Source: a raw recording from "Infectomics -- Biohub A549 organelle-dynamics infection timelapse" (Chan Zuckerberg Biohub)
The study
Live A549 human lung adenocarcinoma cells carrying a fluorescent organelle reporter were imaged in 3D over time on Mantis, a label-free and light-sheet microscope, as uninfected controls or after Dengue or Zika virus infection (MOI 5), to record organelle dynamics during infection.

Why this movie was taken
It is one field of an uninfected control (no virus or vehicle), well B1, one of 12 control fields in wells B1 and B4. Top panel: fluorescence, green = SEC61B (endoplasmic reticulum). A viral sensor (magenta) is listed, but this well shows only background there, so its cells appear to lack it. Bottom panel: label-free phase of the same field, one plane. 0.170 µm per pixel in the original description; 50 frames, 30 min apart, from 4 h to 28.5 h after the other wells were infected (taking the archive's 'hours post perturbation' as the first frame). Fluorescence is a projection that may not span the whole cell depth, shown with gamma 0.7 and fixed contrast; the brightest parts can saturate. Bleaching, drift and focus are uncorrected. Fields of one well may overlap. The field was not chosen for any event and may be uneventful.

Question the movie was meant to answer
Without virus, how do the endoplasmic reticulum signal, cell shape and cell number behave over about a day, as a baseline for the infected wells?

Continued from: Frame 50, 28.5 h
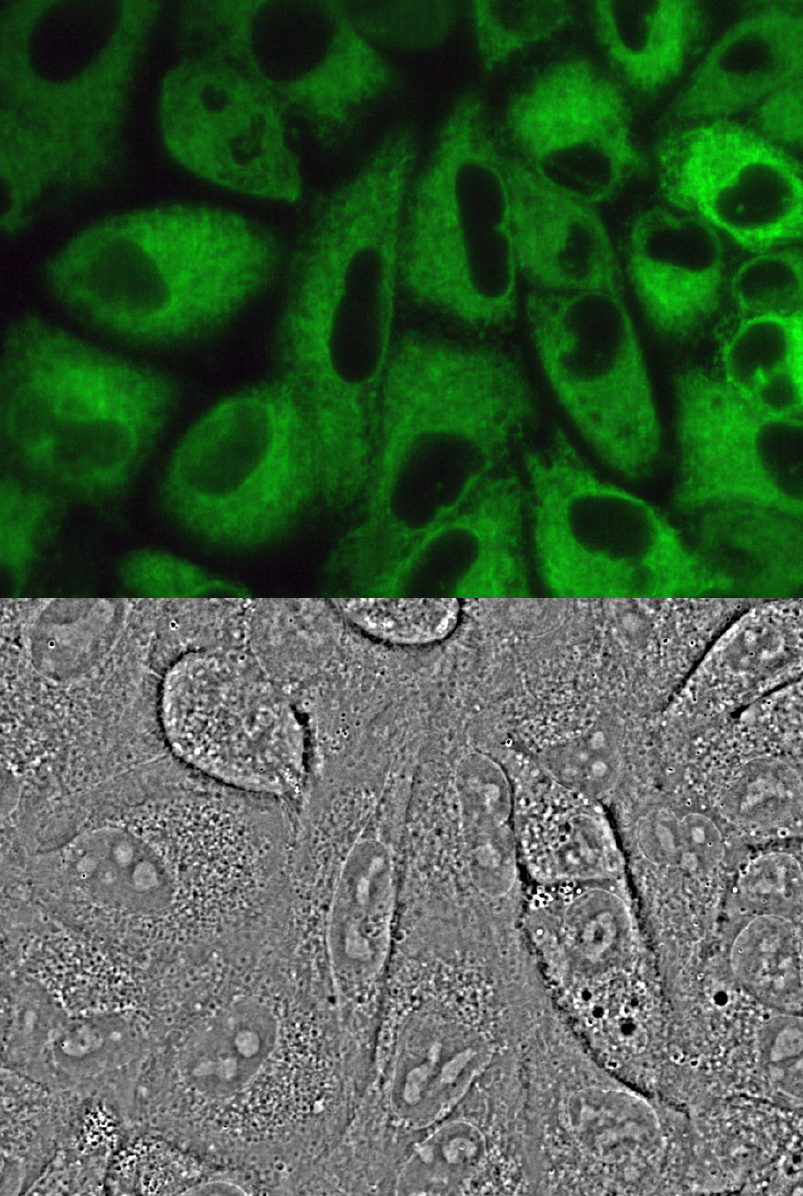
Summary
The uninfected A549 cells grow as a spreading epithelial sheet, and their ER, marked by SEC61B, forms one membrane system with the nuclear envelope. Mitosis drives its largest changes. As a cell rounds or draws in, SEC61B fills the former nuclear area, consistent with envelope breakdown. Cleavage follows within about an hour, and membrane then rims each daughter nucleus, often within another half to one hour.

Three divisions finish by 6.0 h, two by 14.5 h, and single ones at 19.0, 21.0 and 22.5 h. A ninth probably occurs at 23.5 h at the field edge, and a tenth cell is probably entering mitosis at 28.5 h; that cell was born by 6.0 h, giving a cycle of about 22 to 23 h. Two cells at the lower right edge probably also pass through mitosis around 18.5 to 19.5 h, but no cleavage is visible. Daughters flatten over one to several hours, regain clear nucleoli and enlarge their nuclei, many of them lobed or folded. Between divisions, cells crawl, and spreading neighbours close the gap at the left edge by 18.0 h. One nucleus contracts by 9.5 h, recovers by 11.0 h, and its cell divides at 22.5 h. No clear death is seen.

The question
The movie answers this partly. Cell shape is clear: phase shows spread interphase cells, brief rounding for division and respreading (4.0–8.0, 13.5–15.5, 18.0–24.0 h). Proliferation is also clear, with eight well-supported divisions and a probable ninth, but net cell number is less certain because cells cross or divide at the field edges.

ER organisation is answered qualitatively: interphase cells keep perinuclear ER and a peripheral network, with major remodelling around mitosis. ER amount is not answered. Peripheral signal disappears at 7.0, 16.5–17.0 and 22.5 h without phase retraction, and two other control fields of the same well dim at the same times, so the sampled height probably shifted. Fluorescence is also defocused at 12.5, 23.5 and 26.5 h in all three fields. Mean SEC61B signal ends about a quarter below its start despite added cells, with bleaching uncorrected. The fields share one well, so they do not show well-to-well variation.

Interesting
First, many daughter nuclei are lobed. In the right lower daughter, a SEC61B partition alternates between complete and knob-ended (21.0–26.0 h), after its smaller compartment looked separate at 18.0 h. A deep envelope fold sampled at different heights is the likeliest reading; lobing is certain, its cause is not. Three-dimensional imaging with DNA and lamin markers would separate fold, constriction and micronucleus.

Second, sisters keep most ER on the sides away from each other, for about six hours in the eighth pair (22.5–28.5 h). This may reflect inherited centrosome position or simply cell shape. The pattern is clear in a few pairs; the cause is a guess. Centrosome and microtubule labels, with brief nocodazole after cytokinesis, would test it.

Third, one nucleus shortened from about 20 to 12 µm between 8.5 and 9.5 h, then recovered between 10.0 and 11.0 h, and the cell later divided. The reversal is clear, but true volume loss is not established. Nuclear volume measured in 3D, with actomyosin inhibition or osmotic shifts, could distinguish relaxed compression from water loss.

